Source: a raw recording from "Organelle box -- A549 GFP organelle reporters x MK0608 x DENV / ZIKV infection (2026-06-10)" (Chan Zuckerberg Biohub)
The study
Live human lung adenocarcinoma cells (A549), each well carrying one GFP organelle marker and one mCherry virus reporter, are imaged every 6 h with or without dengue or Zika virus, in the antiviral MK-0608 (an inhibitor of viral genome replication) or its solvent DMSO.

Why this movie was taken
It is one of several fields of well D5 (Zika virus plus MK-0608, 30 uM), part of a set with uninfected and DMSO wells; it was not chosen for what it shows. Top left: GFP-TOMM20 (mitochondrial outer membrane), maximum projection that may not span the cells' depth. Top right: label-free phase, one plane. Bottom left: mCherry pAL17, a Zika translocation sensor; from general knowledge, such sensors are anchored in the endoplasmic reticulum and move into the nucleus once cut by the viral protease. Bottom right: merge, GFP green, mCherry magenta. Spinning-disk confocal, 0.352 µm per pixel, gamma 0.7, fixed contrast; the brightest parts can saturate. Four frames, at 0, 6, 12 and 18 h after the first; filming began a few hours after virus was added, dose not given. Cells can move, divide or detach unseen between frames. Bleaching, drift and focus are uncorrected.

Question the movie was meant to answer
With virus and MK-0608 present, do the sensor's location, the mitochondria or the cells change over 18 h, and if so how?

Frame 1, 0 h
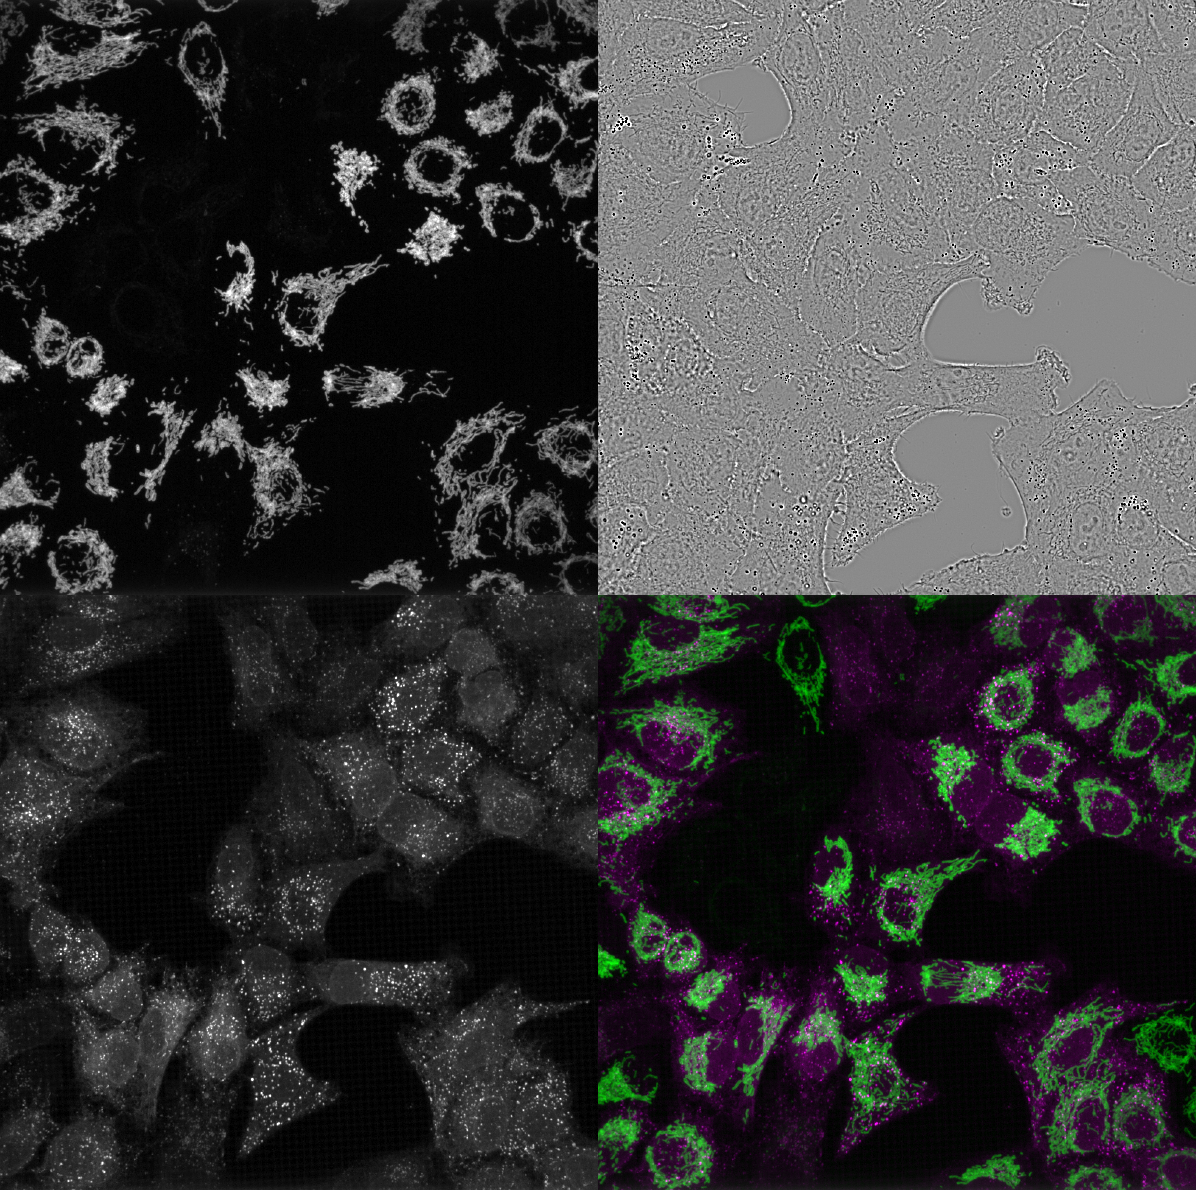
These A549 lung epithelial cells carry Zika virus whose genome replication should be blocked by MK-0608, a nucleoside inhibitor of the viral polymerase. Flaviviruses translate their genome into a polyprotein at the ER, where the viral protease helps cut it up. The sensor exploits that protease: cleavage should free mCherry to gather in nuclei, so it reports protease activity rather than viral RNA. Incoming genomes can be translated before any replication, so a weak early signal is conceivable even with drug; strong, spreading nuclear accumulation would suggest escape.

The cells now look healthy: they lie flat and joined in a sheet broken by smooth-edged gaps. TOMM20 outlines thread-like mitochondria wrapped around nuclei and reaching into elongated processes, with no widespread fragmentation. Two small adjoining cells with matching mitochondrial rings may be recent daughters. Expression is uneven, since phase shows cells where both reporters are nearly absent.

The sensor forms a diffuse haze plus many cytoplasmic puncta, possibly lysosomes, where mCherry resists degradation, or aggregates. Some haze already overlies nuclei, but none stands out as strongly filled. That haze could be uncut sensor above or below the nucleus, or a little free mCherry, so later nuclei must be judged against this baseline.

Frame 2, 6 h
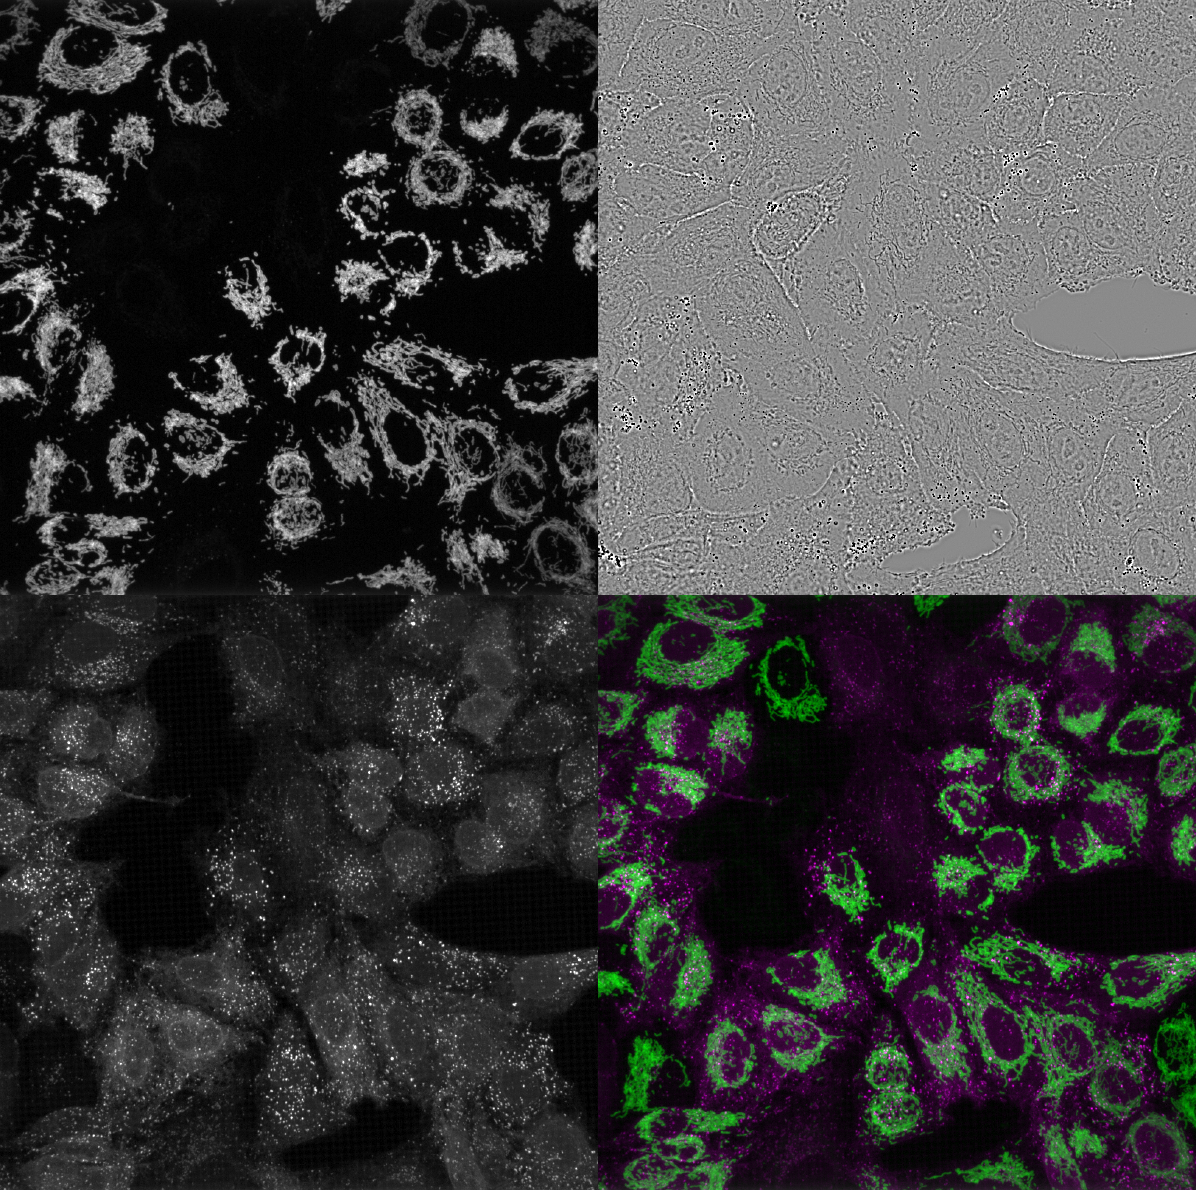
The epithelial sheet is closing its gaps: the upper opening has disappeared and the two larger ones have shrunk, with cells now lying where bare substrate was. Spreading and crawling into free space probably explain most of this, with division adding cells. Two small, closely apposed cells near the lower gap now carry matching mitochondrial rings, suggesting another recent division, while the earlier likely daughters appear larger and farther apart, if they are the same cells. No widespread rounding or loss is evident.

The sensor gives no clear sign of escape from MK-0608. mCherry remains haze and cytoplasmic puncta, and although some nuclei are discernible, none fills strongly beyond the baseline. That fits blocked replication, but cells that never received virus, or too little time for protease to build up, would look the same.

TOMM20 still marks networks around nuclei. Some cells have shorter, scattered mitochondria, whereas spread cells near the lower gap keep long threads, so this is cell-to-cell variation rather than general fragmentation.

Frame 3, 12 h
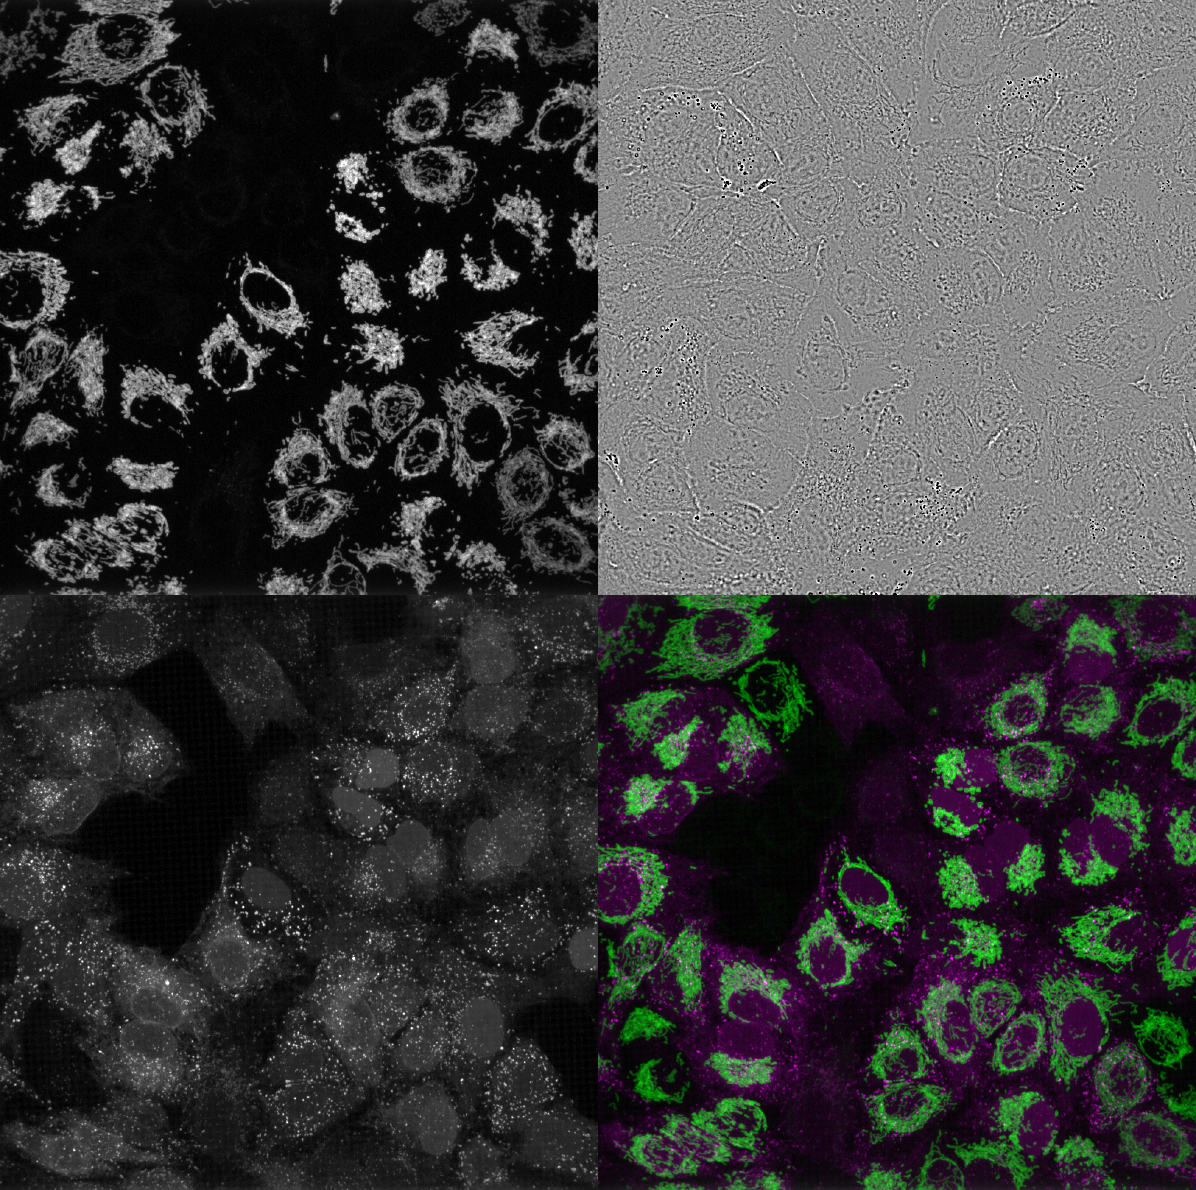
The sensor is now being released into the nucleus in a subset of cells: several nuclei, mostly in the centre and right half of the sheet, stand out as smooth, evenly filled ovals of mCherry, some two to four times brighter than the cytoplasm beside them, which no nucleus clearly was at 6 h. In one such pair the surrounding haze has thinned as the nuclei brightened, as expected if ER-held sensor is cut and imported. Viral protease is therefore probably active despite MK-0608. Uninfected wells imaged in parallel show almost no such nuclei, so drug-independent leakage is an unlikely cause. Translation of incoming genomes could explain it, as could incomplete block of replication; the sensor cannot separate these. Many cells still show only haze and puncta.

Mitochondria do not follow the sensor consistently. Some cells with filled nuclei have short mitochondria bunched to one side, others keep long TOMM20 threads.

The cells look viable: phase shows both remaining gaps closed, and the paired cells near the lower gap have enlarged and spread, supporting recent division. The remaining voids in mCherry are therefore cells expressing little sensor, whose infection is hard to judge.

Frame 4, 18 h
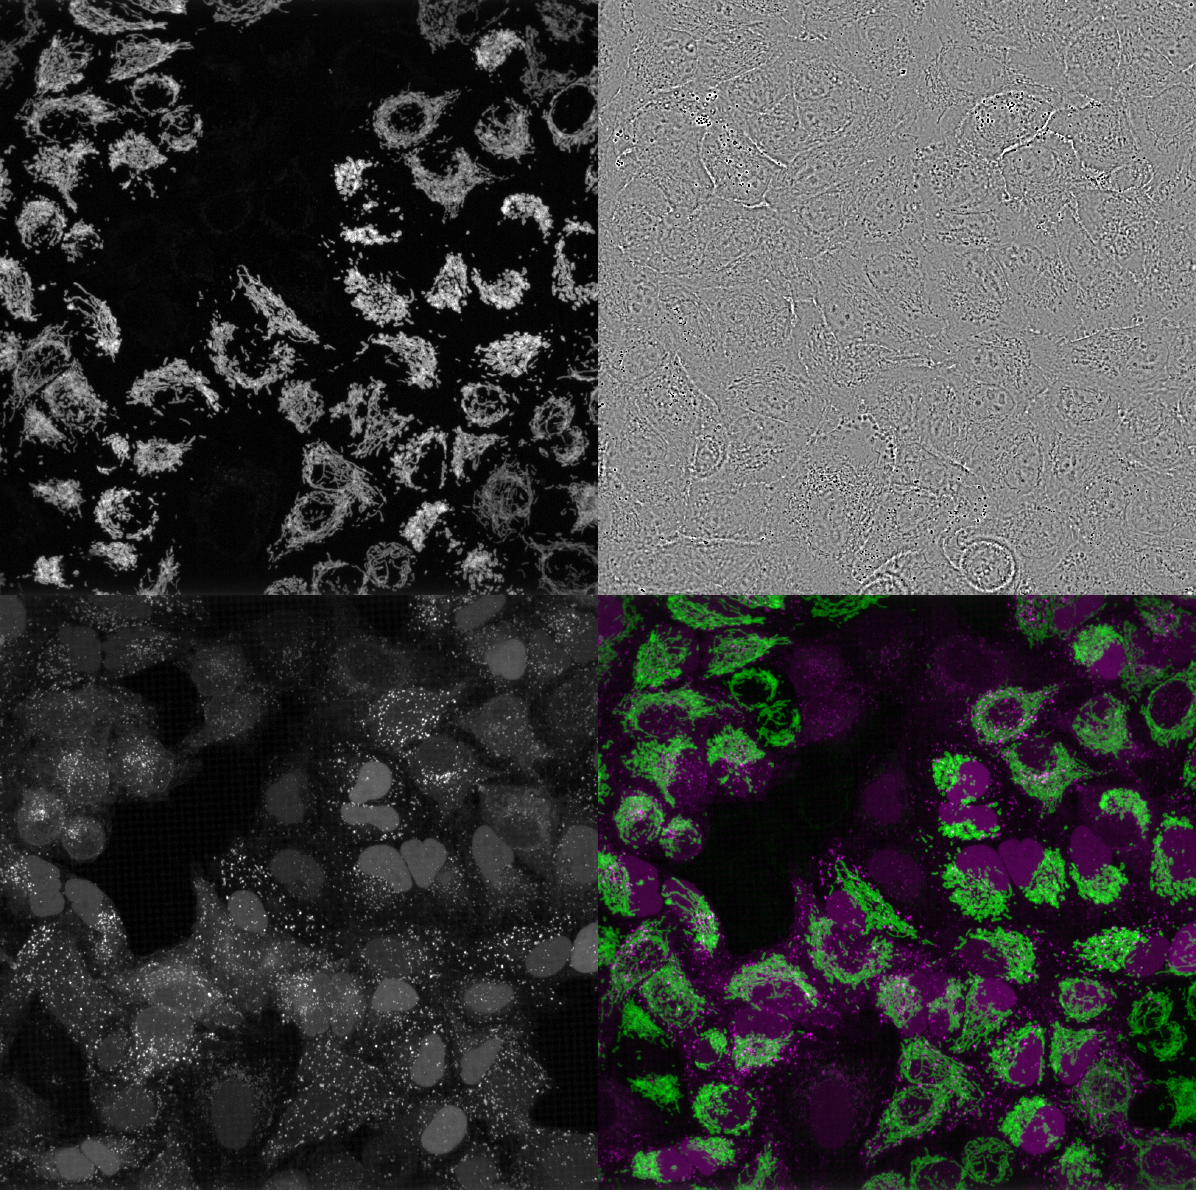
The sensor is now being cut in many more cells: about 20 filled mCherry nuclei stand out across the right half, along the left and upper edges and in the lower left, against fewer than ten at 12 h. Three nuclei that can be matched have brightened roughly 1.5 to 1.9 times. Around the brightest, the cytoplasmic haze has drained while the puncta stay, so the diffuse ER pool is probably being cut and imported, whereas sensor in puncta seems out of the protease's reach. Dim cells with almost no TOMM20 do the same: their haze falls as their nuclei emerge.

Recruitment of new cells makes continuing protease production despite MK-0608 more likely, perhaps from incomplete block of replication. Yet cleaved mCherry may simply accumulate, so translation of incoming genomes remains possible. Uninfected cells do not fill over the same hours, which argues against leakage.

Mitochondria now lie to one side more often in cells with filled nuclei than in their neighbours, many as dense TOMM20 crescents, and a few nuclei look indented. In other work, Zika virus concentrates ER into large clusters beside the nucleus [PMC10754076]; that such clusters push mitochondria and nuclei aside here is a guess, and uninfected cells also show crescents and lobed nuclei. A pair of cells with puncta and no strong nuclear filling keeps long threads, but one filled nucleus also has a long-thread bundle beside it.

The sheet stays intact. Small paired cells suggest continued division, and one cell near the lower edge, with little sensor, has rounded, perhaps for mitosis.

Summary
These A549 cells carry Zika virus while MK-0608 should block copying of its genome. Any viral protein made at the ER, from incoming or newly copied genomes, can include protease, which should cut the sensor and free mCherry to enter nuclei. At 0 h and 6 h the sensor was haze and cytoplasmic puncta, with no nucleus clearly filled. By 12 h a subset of nuclei, mostly in the centre and right half, had filled evenly. By 18 h about 20 had filled, several of them brighter, including cells at the left edge and lower left, while others still showed only haze and puncta. Haze drained from the cytoplasm around the brightest nuclei but puncta stayed, as expected if the diffuse ER pool is cut and imported.

TOMM20 marked rings, threads and some one-sided clusters from the start. By 18 h cells with filled nuclei more often had dense mitochondria packed to one side, though the match was imperfect. Meanwhile the cells spread and probably divided, closing gaps that covered about a tenth of the field at 0 h and none at 12 h. No widespread rounding or loss was visible.

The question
The sensor's location changes: nuclear filling is absent or doubtful at 0 and 6 h, clear in some cells at 12 h and common at 18 h. Mitochondria differ in a subset, most visibly at 18 h, but uninfected cells also show one-sided clusters, so the link to infection is suggestive. The cells fill the gaps by 12 h and stay attached.

Comparison fields narrow the cause. In two uninfected fields, one with drug and one with DMSO, almost no nucleus filled in 18 h, so leakage is unlikely. In two Zika fields with DMSO, the first strong filling came by 6 h and more than 20 nuclei per field had filled strongly by 12 h, against three here. Drug-treated cells therefore lag by roughly 6 h, which fits a slowed but not abolished infection; a second drug-treated field had only three strongly filled nuclei at 18 h. With one well per condition this is not proof. In Vero cells 11 µM of this compound almost completely blocked Zika antigen [PMC4862633], so 30 µM might have been expected to do more. Whether the remaining protease comes from incoming genomes or incomplete block is still open.

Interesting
1. Mitochondria crowd to one side of filled nuclei, some of them indented (18 h). Zika virus is known to concentrate ER beside the nucleus [PMC10754076], which may push both aside. Confidence is moderate for the association within this field, low for the cause, because uninfected cells also show crescents and lobed nuclei. Image an ER marker with the sensor, stain for viral double-stranded RNA, and score crescents blind in infected and uninfected wells.

2. Filled nuclei cluster: at 18 h about 65% of a nucleus's three nearest scored neighbours share its state, against 49% when labels are shuffled. Daughters may inherit virus or cleaved sensor, or neighbours may infect one another; uneven virus delivery could also produce this. Confidence is moderate for the clustering in this one field, low for the cause. Track lineages at 10 to 15 min intervals, with and without entry-blocking antibody.

3. Several cells with little sensor and almost no TOMM20 also show dim but distinct nuclei at 18 h, two of them more than three times brighter than their own cytoplasm, whose haze fell as the nuclei emerged. Filling therefore does not require high sensor expression, and brightness alone may miss infected cells. Confidence is moderate to high, since dim uninfected cells show much weaker contrast. Measure nuclear-to-cytoplasmic ratios per cell, and repeat with an uncleavable sensor.

